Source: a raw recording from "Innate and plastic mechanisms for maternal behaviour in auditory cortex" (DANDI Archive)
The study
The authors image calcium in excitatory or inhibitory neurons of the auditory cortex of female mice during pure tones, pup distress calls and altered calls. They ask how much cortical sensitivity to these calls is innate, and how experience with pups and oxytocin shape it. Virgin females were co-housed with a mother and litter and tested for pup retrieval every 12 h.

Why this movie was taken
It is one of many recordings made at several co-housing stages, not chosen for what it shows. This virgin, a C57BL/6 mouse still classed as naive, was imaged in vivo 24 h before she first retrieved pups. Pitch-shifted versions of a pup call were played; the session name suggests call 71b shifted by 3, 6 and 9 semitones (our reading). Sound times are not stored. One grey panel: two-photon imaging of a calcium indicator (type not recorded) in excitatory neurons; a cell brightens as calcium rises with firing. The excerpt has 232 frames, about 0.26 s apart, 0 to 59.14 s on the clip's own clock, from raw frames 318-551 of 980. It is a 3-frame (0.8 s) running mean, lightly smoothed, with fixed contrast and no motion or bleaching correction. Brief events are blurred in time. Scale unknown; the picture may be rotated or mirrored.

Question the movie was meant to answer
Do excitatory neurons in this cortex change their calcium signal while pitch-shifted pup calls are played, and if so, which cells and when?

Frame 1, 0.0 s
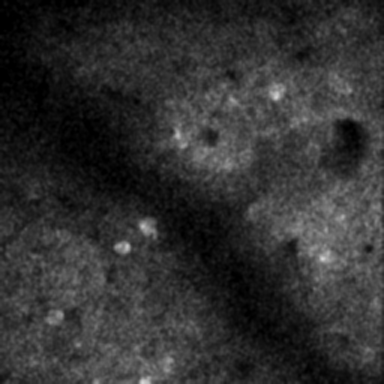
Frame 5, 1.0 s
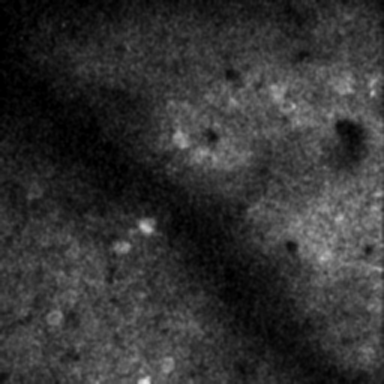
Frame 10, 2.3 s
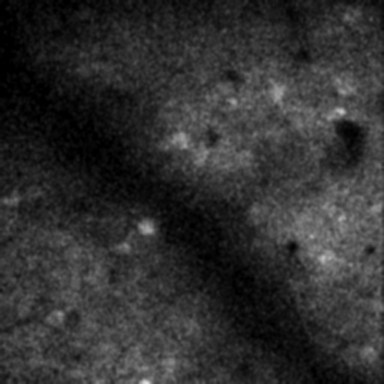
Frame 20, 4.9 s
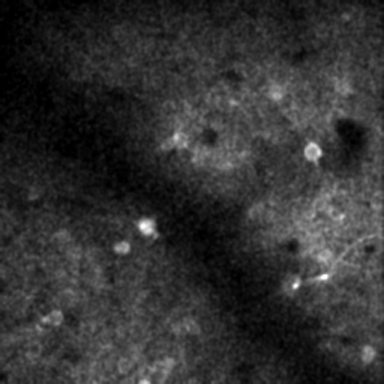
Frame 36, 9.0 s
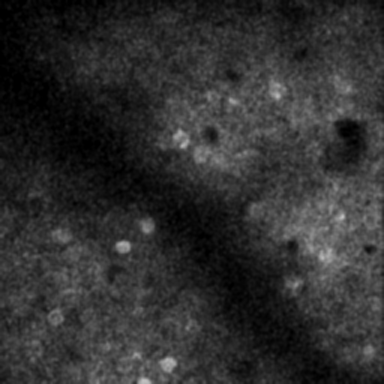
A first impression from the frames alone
The most vigorous neuron may be locked to the 10 s cycle after all, dipping at the shared rise and rebounding about a second later. Aligned to the six neuropil peaks, this cell repeats a pattern that the summary called unlocked. It is slightly dimmer at 1.0-1.5 s and brighter by 3.3 s. It is only an open ring at 11.3 s and bright by 12.8-13.3 s. It dips at 22.0-22.3 s and regains signal at 22.8 s, dips near 32.2 s and rebounds at 33.0 s, and dims at 52.7-53.2 s before climbing from 53.5 s. In the fifth cycle it is saturated or on a plateau, so it cannot be judged. Sound-driven inhibition followed by rebound or offset firing is known in auditory cortex and would give this order. That this cell is doing so here is inference. Some dips could be ordinary decay between bursts, and the rebound delay varies from about 0.8 to 1.8 s.

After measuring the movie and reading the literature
One cell's dip-and-rebound timing is not established
One very active neuron reaches a local low point near each of six presumed pup-call presentations and then brightens, but neither the dips nor the rebounds are larger than at random times, and the tight timing rests on one cell chosen after seeing the movie.

What could not be tested comes first. Only six cycles are in this clip and sound times are not stored, so folding all raw frames or aligning to the log was impossible. Among the tests that could be run, the two that measure size came out against the claim.

The first reader proposed that the most vigorous neuron pauses when its neighbours respond to a pup call, then rebounds. The cycle itself is real: the field brightens every 10.24 s, and mouse NV43, also given pitch-shifted calls, has the same period and nearly the same phase.

The neuron has a local low point near the field peak in 6 of 6 cycles, without background subtraction. A clear dip and rebound is usable in 4 of 6. In three of these the low point follows a burst and stays above the cell's recent minimum. Signal fades much as after bursts elsewhere. A stop in firing is enough; inhibition is not seen.

Evidence on timing is mixed. Leaving phase and window free gives p 0.027-0.09 on the raw trace at low thresholds and 0.11-0.37 at high ones. Subtracted traces give p below 0.01 at most thresholds, but subtraction favours this result. Unsaturated pixels prefer a trough before the sound. In a scan of 25 somata the target has p 0.04, unremarkable for a cell chosen by eye. Dip depth against random times is p 0.067 raw and 0.029-0.036 subtracted.

Evidence on size is negative: the rebound is no larger than at random times (p 0.23), and the cycle average has no trough. Injected effects of 0.3 log units would usually be found, but 0.2 would be missed about half the time. The same cell in the later recording, with other calls, shows 2/6 (p 0.38).

The excerpt and processing matter. The three-frame average blurs events by 0.8 s and can join or split bursts; display clipping hides size in cycles 3 and 5, and may carve dips in a saturated plateau; showing six of about 24 cycles could produce 6/6 by selection. Averaging cannot by itself create locking to the cycle.

The nearest paper that I opened, PMC13725235, reports cortical offset responses, with preceding inhibition detected only electrically. PMC7275866 reports offset responses to pup-like calls and call-inhibited units. What would be new is one calcium example. The source paper could not be read.

Verdict: dips seen; locking to sound undecided and more likely coincidence (about 58%); inhibition and rebound not supported. This concerns one cell only.

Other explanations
1. Sound-driven pause in firing, then resumption or offset firing: about 22%. For: trough timing; mean at 91-96th percentile after the peak. Against: no below-baseline trough in cycles 2, 4, 6; failed amplitude tests; 0 of 1 repeat (different calls, weak evidence). Inhibition itself untested.
2. Short onset response, return to baseline, second bump: about 18%. For: bumps at phase 0-2 in 4 of 6 cycles, and unsaturated pixels prefer a trough at phase 38, just before them. Against: the bumps start before the field rise; absent in cycles 1 and 5; peak locking p 0.11-0.99.
3. Artefact: about 2%. See below on averaging; motion negligible; up to 66% of soma pixels saturate in the brightest frame, but 6% or less in cycles 2 and 4.

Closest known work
PMC13725235 (nearest; passages opened): two-photon imaging of mouse auditory cortex shows offset responses, often with onset or sustained ones; rebound is named as a usual mechanism. Same: cortex, method, offset idea. Differs: 500 ms artificial sounds, 15 repeats, thousands of cells. Inhibitory responses before an offset were detected only by electrophysiology. Left as new if true: the sequence seen by calcium in one cell to pup calls.
PMC7275866 (passages opened): offset responses to pup-like calls in maternal and non-maternal females, and purely call-inhibited units; post-inhibitory rebound is allowed as one cause. Differs: single units, short sounds.
PMC3403242 (opened): call-evoked inhibition differs between virgins and mothers; no rebound.
PMC5156950 (passages opened): distress sequences suppress later spiking in bat cortex.
PMC8387235 (passages opened): same group, pup-call responses during co-housing; no rebound in those passages.
PMC2709999 (call-evoked inhibition): could not be opened.

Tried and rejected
Needed but impossible here: folding all 980 raw frames, and alignment to a stimulus log. First ROI was centred about 9 px off and was redrawn; the right-hand neuropil plot in a check was an indexing slip. Subtraction as the cause of the dips is rejected (raw trace dips too), though subtraction does lower the p-values. Stimulus onset at multiples of 40 raw frames is inferred; NV43 supports it (field peak 5 frames after predicted onset, 4 here), but the other four movies do not show that phase and period together; rec_15980990 has a broad 40-frame-like period at another phase. Alignment of rec_15981083 by correlation was poor (error 0.72); the same cell was accepted by eye from vessel, hole and soma.
Changes from my first version: removed a sentence about 'eight months of sound history', which had no basis; corrected 'cycle absent' for rec_15980990 and the onset-to-trough range; added the favourable p-values that I had left out; ran injections and a scan of all movies.

